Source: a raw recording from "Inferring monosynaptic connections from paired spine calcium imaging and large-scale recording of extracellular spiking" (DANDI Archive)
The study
Embryonic Wistar rat cortical neurons are cultured on microelectrode arrays of 26,400 electrodes. Calcium in dendrites and spines is imaged while about 1,000 electrodes record network spiking, to ask whether the neuron driving a given spine can be identified by matching its calcium signal to spike trains.

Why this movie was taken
It is one recording of the collection (culture 2282), not chosen for its content. Activity is spontaneous; no stimulus or drug is recorded. An unnamed fluorescent indicator brightens as calcium rises in cell bodies, dendrites and spines. Left: fluorescence, fixed contrast, gamma 0.6. Right: same field as dF/F against each pixel's 25th percentile in this clip, black -6.9% to white +103.8%; the camera offset is not removed, so true changes are understated. One spinning-disk confocal plane at 6.8 frames/s, two raw frames averaged per frame (about 0.29 s): 160 frames, 0 to 46.42 s, excerpted from a longer recording. Motion and bleaching are uncorrected; scale not recorded. Simultaneous electrodes sorted 159 units, not necessarily cells in view; their summed firing peaks repeatedly, mostly 1 to 2 s apart (for example 1.5, 17.0, 19.4 and 43.7 s).

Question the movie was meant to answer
Where and when does calcium change in these cell bodies and processes, and how do the changes relate in time to the recorded network firing?

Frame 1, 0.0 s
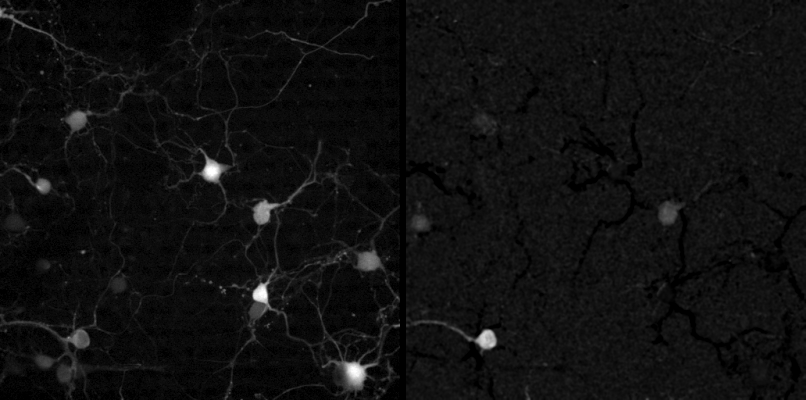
This is a sparse network of rat cortical neurons grown on an electrode array, with cell bodies linked by long, branching dendrites and finer neurites that are probably axons. In such cultures, excitatory synapses recruit many neurons into shared bursts. Spikes open voltage-gated calcium channels in the soma and dendrites, and synaptic input admits calcium locally through NMDA receptors. Pumps and buffers then clear it over hundreds of milliseconds or longer, so the indicator reports a smoothed trace of firing. The experiment asks which compartments join each spontaneous burst recorded by the electrodes.

The clip opens with most of the network at low calcium, probably in the trough that follows a burst just before recording begins. The dendrites of the central star-shaped neuron and of the cells at lower right lie below their own 25th percentile, so their calcium is near the bottom of its range. The central soma is bright in raw fluorescence yet near baseline in dF/F, reflecting indicator content or resting calcium rather than a current rise. The exception is the lower-left neuron: its soma is about 75% above baseline while its thick process is only about 15% above, as expected if it fired shortly before and the larger soma clears more slowly. A neuron right of centre and two left-hand somata are modestly raised, perhaps for the same reason.

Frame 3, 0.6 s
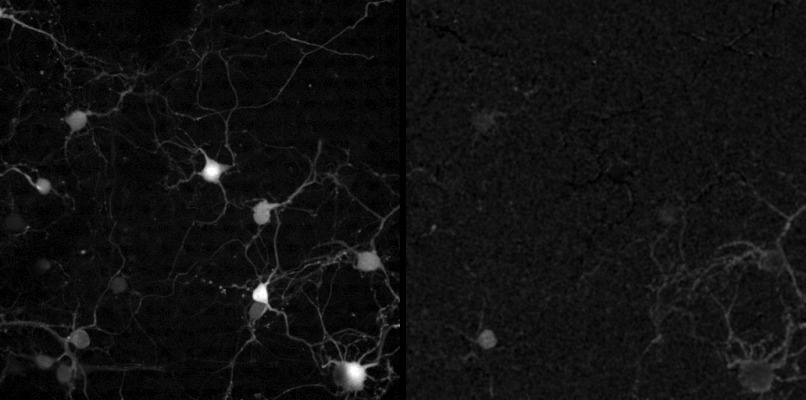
Calcium rises weakly across several dendritic trees and then clears, while the lower-left neuron recovers from its earlier activity. By 0.3 s, dendrites of the upper-left, left-edge, central and lower-right neurons have moved from below baseline to roughly 5 to 16% above it, and the right-of-centre dendrite rises further. By 0.6 s the signal persists mainly in the lower-right group, where the two somata are now faintly raised too. The dendrites change more than the somata, which fits thin processes, whose large membrane area relative to volume lets modest influx change calcium quickly. Shared synaptic drive or a few spikes could be the source, and the images cannot separate them. Immobile bright puncta and the long smooth neurites near the top of the field keep their brightness while the dendrites reverse, so the initial deficit was a real calcium trough rather than a change of focus.

The lower-left soma loses most of its elevation in 0.6 s, and its thick process fades sooner, consistent with faster clearance in a smaller volume. The right-of-centre soma also declines. All this precedes the 1.5 s firing peak, so it is not that burst's response.

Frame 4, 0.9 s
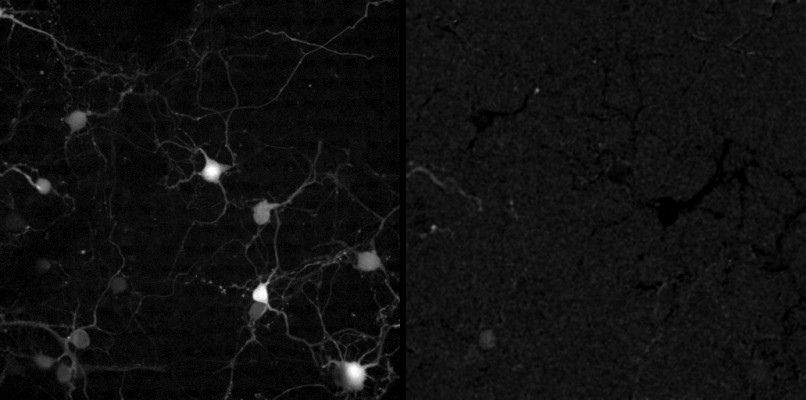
The network settles into a quiet trough between bursts, as calcium is cleared from most cells faster than it enters. The lower-right group loses the weak dendritic signal it had at 0.6 s, and both somata return to near baseline, so that rise was brief. The right-of-centre neuron drops below its own 25th percentile through its soma and thick branching dendrite, and the upper-left neuron does likewise. Pumps and exchangers probably lower their calcium together because spiking has paused.

One site escapes the trough: a small spot where the upper-left neuron's thick dendrite begins to divide is brightly raised while the shaft leading to it and the soma are both below baseline. Calcium confined to so short a stretch is more easily explained by local synaptic input, perhaps through NMDA receptors, than by spikes travelling back from the soma; an axonal bouton crossing there is the alternative.

The lower-left soma keeps decaying. Against the trend, a neurite running past the left-hand soma brightens by about 11% with little somatic change, which could be local synaptic input or a few spikes visible first in a thin process.

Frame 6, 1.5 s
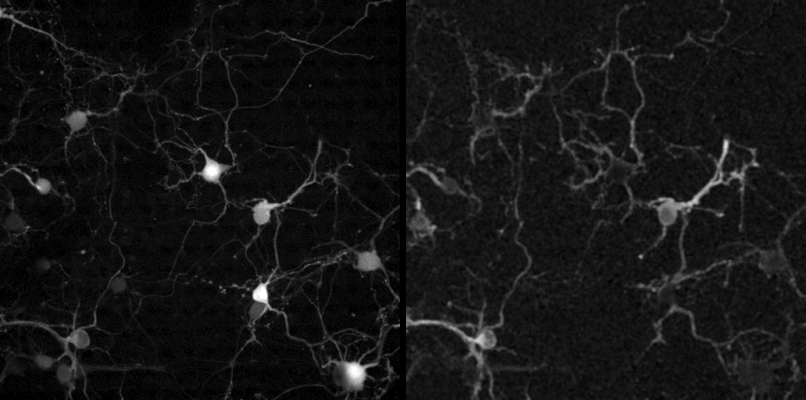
The network now fires a shared burst, with calcium entering dendrites across most of the field at the recorded 1.5 s firing peak. Recruitment is staggered. By 1.2 s the lower-right cells, the central neuron and the right-of-centre dendrite are weakly raised, and the left-edge neurite is already bright, while the upper-left soma is still below baseline. By 1.5 s the upper-left dendrites, the right-of-centre neuron, the lower-left neuron and a second left-edge cell have joined, the last two most strongly in their main processes (about 50%), as some fine lower-right branches fade. Excitation probably spreads through recurrent synapses, although 0.29 s frames cannot trace its path.

The right-of-centre soma and thick dendrite swing from below baseline to nearly 40% above it, suggesting that several spikes opened calcium channels throughout the cell. The central soma rises only about 5% beside its active dendrites, consistent with its smaller surface-to-volume ratio and bright baseline; it may still have spiked. The left-edge neurite, already active at 0.9 s, brightens a frame before the main recruitment, with a smaller rise in its soma, so that cell was probably firing ahead of the burst.

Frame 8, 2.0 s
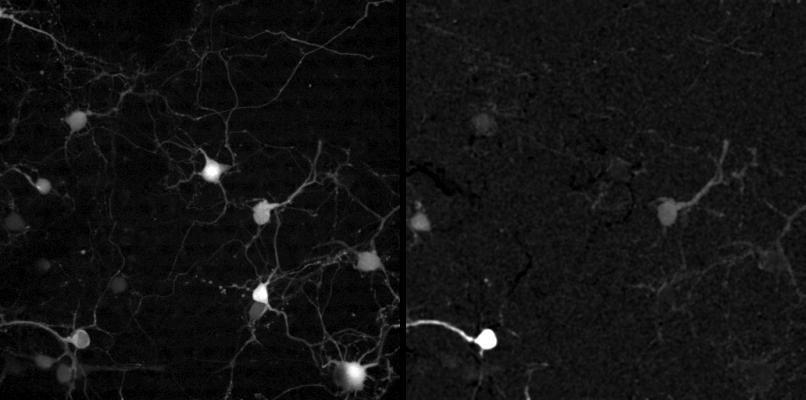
The burst ends across the network, and how long each compartment stays bright now depends mainly on how fast it clears calcium. The lower-left neuron took the largest load: by 1.8 s its soma has more than doubled its fluorescence, passing the top of the dF/F scale, and its thick leftward process has reached the top. By 2.0 s the process has lost about 40% of its peak while the soma has hardly changed. The fast fall of the process suggests that strong firing has stopped, and that the soma stays bright because a large calcium load is cleared slowly from a large volume. The thin branches around it, including the long ascending process, fall to or below baseline at the same time. Clearance alone could explain that, but some may belong to an overlapping neighbour; my earlier notes may have merged two cells.

Elsewhere, the upper-left and central dendrites are still raised at 1.8 s but lose nearly all their signal by 2.0 s, as influx stops and thin processes clear quickly. The upper-left soma peaks after its dendrites and remains faintly raised, and the right-of-centre soma keeps about two thirds of its signal. The left-edge neurite, an early participant, fades first and drops below baseline. Faint signal lingers in the right-edge dendrites.

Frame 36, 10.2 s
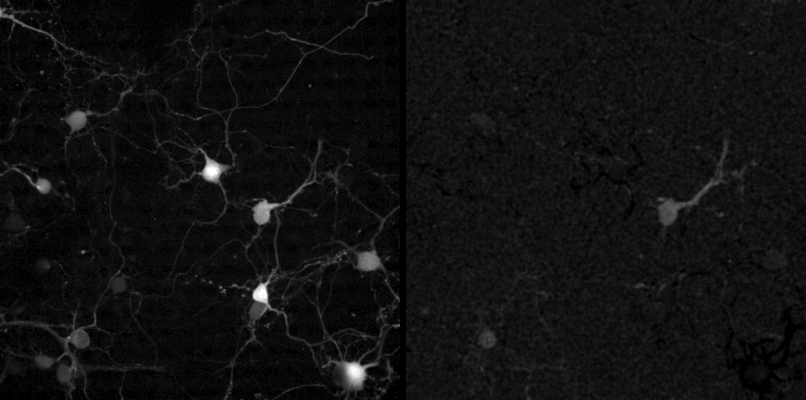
The network bursts about every two to three seconds, and its cells do not all follow the same rhythm. Calcium rises across the upper, central and lower-left trees at 3.2 to 3.5 s, 5.5 s and 8.2 to 8.5 s, each with a recorded firing peak (3.4, 5.5 and 8.2 s). At 9.9 s the upper and right-of-centre trees rise again without a listed peak, so cells in view can be active together without a large culture-wide surge. Around 5.0 s the right-of-centre and lower-right cells respond while the upper-left and lower-left trees barely do.

The lower-right dendrites rise more often, about every 0.9 s (3.2, 4.1, 5.0, 6.1, 7.6, 8.2, 9.1 and 9.9 s), so only some of their events fall on shared bursts. They start ahead of the upper trees at 3.2 s, but are fading by 5.5 s and rise together with them at 8.2 s. They probably form a partly independent subcircuit. By 10.2 s they are below baseline, perhaps because afterhyperpolarization or synaptic depression suppresses activity.

The lower-left soma more than doubles in all three bursts, then decays for over 1.5 s, slower than its process, with no visible response at 9.9 s, so slow clearance explains much of its persistence. The ascending and downward branches fall below baseline while it stays bright, allowing for an overlapping second neuron. The right-of-centre neuron remains modestly raised.

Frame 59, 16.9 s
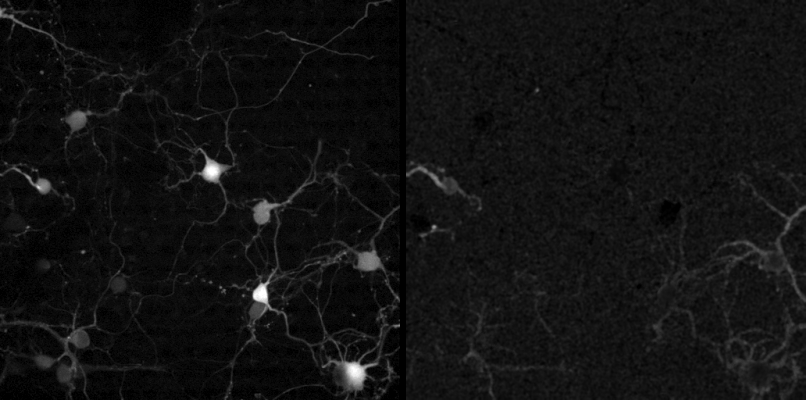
The network fires three shared bursts, at 10.5, 12.8 and about 15 s, each within a frame or so of a recorded firing peak (10.4, 12.6 and 14.9 s), and begins recruiting cells again by 16.9 s, just before the 17.0 s peak. The lower-left neuron responds unequally: its soma reaches only about 25% at 10.5 s, sinks below baseline from 11.7 to 12.6 s, then more than doubles at 12.8 s. The burst near 15 s builds in two steps. Upper, central, right-of-centre and lower-right trees rise at 14.6 s while the lower-left process is silent, and that neuron joins only at 14.9 to 15.2 s, probably once recurrent excitation has accumulated. By 15.8 s the central, right-of-centre and lower-right dendrites have dropped below baseline, while the right-of-centre soma stays raised until it too falls, again fitting slower somatic clearance.

The left-edge neurite, below baseline at 15.5 to 15.8 s, is strongly raised from 16.3 s, so its activity builds between bursts. At 16.3 s the spot on the upper-left dendrite also lights about 45% with only a weak rise in its shaft and soma, pointing again to local input. At 16.9 s the ascending, downward and rightward lower-left branches brighten while the thick process stays dark and the soma near its baseline, good evidence that they belong to a second, overlapping neuron.

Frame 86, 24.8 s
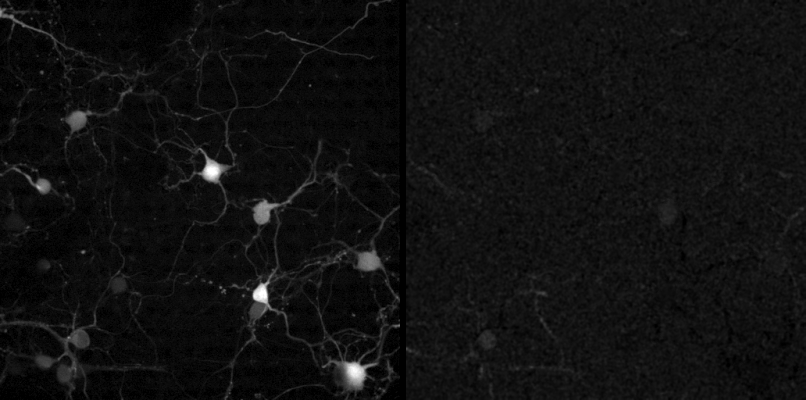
The network repeats strong shared bursts about every two seconds and is now quiet. Nearly all upper, central, left-edge and lower-left trees brighten at 17.2, 19.6, 21.6 and 23.6 s, each within a frame or so of a recorded firing peak; those at 17.0 and 19.4 s are the largest listed. The lower-right trees do not always follow: at 19.6 s the lower-centre and lower-right cells stay near baseline while the others peak. The left-edge neurite behaves differently again, climbing in the second before each of the last three bursts and falling below or near baseline after it, as if that cell fires between bursts and is then silenced, perhaps by afterhyperpolarization.

A partial event comes at 22.5 to 22.8 s, with no listed firing peak. The right-of-centre neuron is strongly raised while the central and lower-right dendrites are weak and the lower-left process is nearly silent, so a cell can be driven hard without full network recruitment. By 23.1 s its dendrite has faded and its soma lingers.

At 23.4 s the left-edge neurite and lower-right dendrites rise modestly; a frame later nearly every tree is bright, probably as recurrent excitation spreads. The lower-right dendrites rise weakly at 24.2 s and the upper and central ones at 24.5 s, but no burst follows by 24.8 s. Synaptic depression may have limited recruitment.

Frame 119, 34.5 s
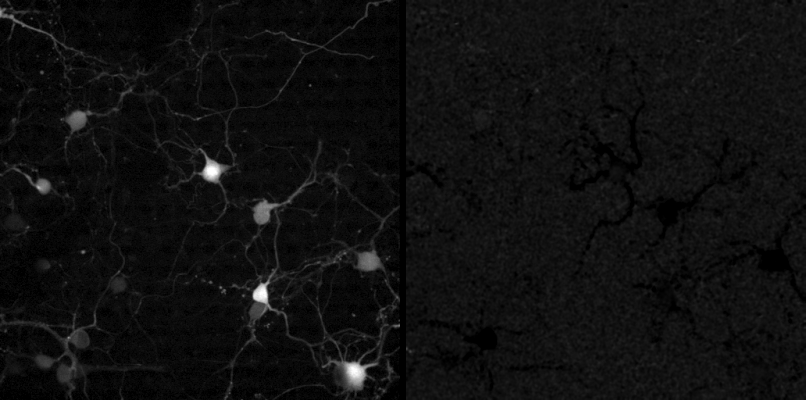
The network is in a deep trough after five more shared bursts, at 25.7, 27.7, 29.8, 31.8 and 33.9 s, each close to a recorded firing peak. As they pass, the lower-left neuron drops out. Its soma reaches about 75% at 25.7 to 26.0 s, under 30% in the next two bursts, and then stays below baseline from 30.7 s on, even as neighbouring branches faintly rise at 31.8 and 33.9 s, which supports a separate second neuron. Inhibition, slow adaptation or insufficient synaptic drive could keep it silent; the movie cannot distinguish them.

The right-of-centre soma alternates, rising strongly at 27.7 and 31.8 s but only weakly at 29.8 and 33.9 s. In the weak bursts the lower-right trees had peaked earlier and were below baseline; in the strong ones they were active together with the upper trees. It may therefore receive input from both groups and fire most when they coincide. Such opposite changes, with immobile puncta steady, reflect activity rather than focus.

Before the last burst the left-edge neurite stays raised from 32.4 s, and a few tiny spots, possibly spines or boutons, light up near the upper-left neuron's main dendrite at 33.0 to 33.3 s. That dendrite brightens at 33.6 s and peaks at 33.9 s, when its soma joins and outlasts it. Central dendrites are below baseline by 34.5 s.

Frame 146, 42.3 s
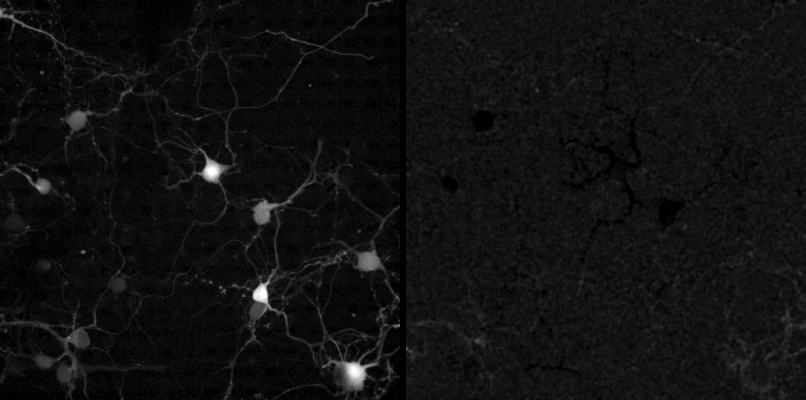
The network still bursts about every two seconds, but its participants regroup from one event to the next. Shared bursts at 35.3 to 35.6, 37.4 to 37.7 and 39.4 to 39.7 s follow recorded firing peaks at 35.4, 37.4 and 39.4 s. In the first two, the lower-left neuron's thick process rises by about a quarter while its soma stays within a few percent of baseline, as if synaptic input reached the process but fired the cell little or not at all. At 39.4 to 39.7 s the soma doubles again, so its silence was temporary and the cell was neither dying nor bleached. At 40.3 s it and the right-of-centre neuron are still raised, which is slow decay from that burst, while the central dendrites are already below baseline.

Near the 41.5 s firing peak the response splits in two. At 41.2 s the lower-left neuron, a second left-edge cell and the right-edge and lower-centre dendrites rise, with weaker central involvement; at 41.7 s the upper-left and central trees take over, the lower-left rises again, and the right-edge cell stays nearly quiet. The left-edge neurite misses the first part and joins the second. This fits loosely coupled subcircuits, with recently active cells perhaps limited by synaptic depression or afterhyperpolarization.

At 42.3 s most cells are in a trough; the upper-left and right-of-centre somata remain below baseline while their dendrites are near it.

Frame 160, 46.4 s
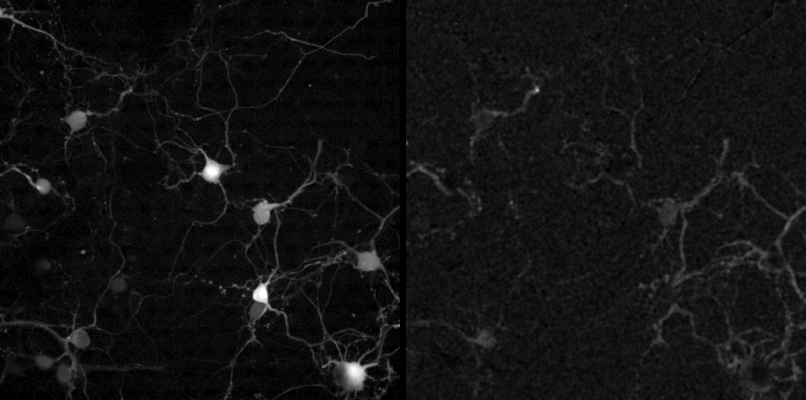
The network completes two more shared bursts, at 43.8 and 45.5 s, close to the recorded peaks at 43.7 and 45.3 s, and begins re-engaging its right-hand cells by 46.4 s. At 43.8 s the upper-left, central, left-edge and lower-left trees are strongly raised while the lower-centre cell hardly responds and the right-of-centre soma rises only about 20%. By 44.4 s most right-hand and central trees are below baseline while the lower-left soma and process remain raised, consistent with slow clearance. The right-hand dendrites rise briefly at 44.7 s. The central, upper-left and second lower-left neuron's branches brighten at 45.3 s, while the right-edge cell falls below baseline, so neither group is a fixed leader.

At 45.5 s recurrent excitation probably recruits nearly every tree, including the lower-right ones, and this time the right-of-centre soma rises by more than 55%, again strongest when both groups are active. By 46.1 s right-edge and lower-right dendrites have fallen to or below baseline, while the right-of-centre soma stays raised.

The spot where the upper-left dendrite divides outshines the rest of its tree at 43.2 to 43.5 s, alone at 45.0 s and again at 46.4 s. Its return at the same place, as at 0.9 and 16.3 s, favours a repeatedly driven synaptic site over chance.

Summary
Cultured cortical neurons excite one another through recurrent synapses, so spontaneous activity gathers into network bursts. Spikes and synaptic input admit calcium, which pumps and buffers then clear. Here, most upper, central and left-hand dendritic trees brightened together about every 2 s, in more than 20 shared bursts (for example 1.5, 3.5, 12.8, 17.2, 19.6, 27.7, 43.8 and 45.5 s), and mostly faded within about half a second. Somata often stayed raised longer, probably because of their larger volume; in cultured hippocampal neurons too, calcium develops faster in dendrites and is slower in the soma [PMC9795003]. Between bursts many dendrites sank below baseline, while immobile puncta stayed steady, so these troughs are not focus changes.

Participation was unequal. The right-of-centre neuron was often strongly raised, while the central soma rose only about 5 to 13% beside active dendrites. The lower-right trees rose about every 0.9 s, roughly twice as often as the upper ones, and no group consistently led. The lower-left soma more than doubled in most bursts until about 22 s, weakened, was silent from about 31 to 39 s, and returned at 39.4 s.

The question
Largely answered at the level of bursts. Calcium rises first or most clearly in dendrites, lasts longer in several somata, and is occasionally confined to one process or spot. All 21 listed firing peaks of 295 or more spikes coincide, within about half a second, with a rise in the upper and central trees, whose size follows the spike count (r about 0.74). The lower-right trees follow it poorly (r about 0.18); several smaller peaks (7.6, 13.7, 32.9 s) match rises mainly there or in the right-of-centre cell. The relation is not perfect: clear events at 9.9 and 22.8 s have no listed peak. Frames of 0.29 s cannot resolve spike order, identify which unit is which cell, or separate spikes from synaptic input.

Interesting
First, the lower-left soma's transients shrink and shorten, stop from about 31 to 39 s, then return, while its thick process still rises by a quarter at 35.6 and 37.7 s. Input may have persisted while output failed, through slow adaptation, synaptic depression or inhibition; models of cultured networks invoke both fast depression and slower cellular adaptation [PMC3795681]. I am confident of the pattern, since recovery argues against bleaching, but not of the cause. Patch recording with and without GABA-A block would test it.

Second, the lower-right trees are sometimes in a trough as the upper cells peak (29.8 and 33.9 s), and the right-of-centre soma then responds weakly, but strongly when both groups coincide (31.8 and 45.5 s; rank correlation about 0.5 over 23 events). This suggests loosely coupled subcircuits converging on that cell. I am moderately sure. Longer recordings with located units, plus local stimulation, would test it.

Third, a spot where the upper-left dendrite divides lights alone or above its shaft in about 19 episodes, mostly in the second or so before a burst, when the left-edge neurite is also climbing. It could be a repeatedly driven synapse, a local dendritic event or a crossing bouton. I am confident that it recurs, not of its nature. Faster imaging, NMDA receptor block and matching to individual units would help.

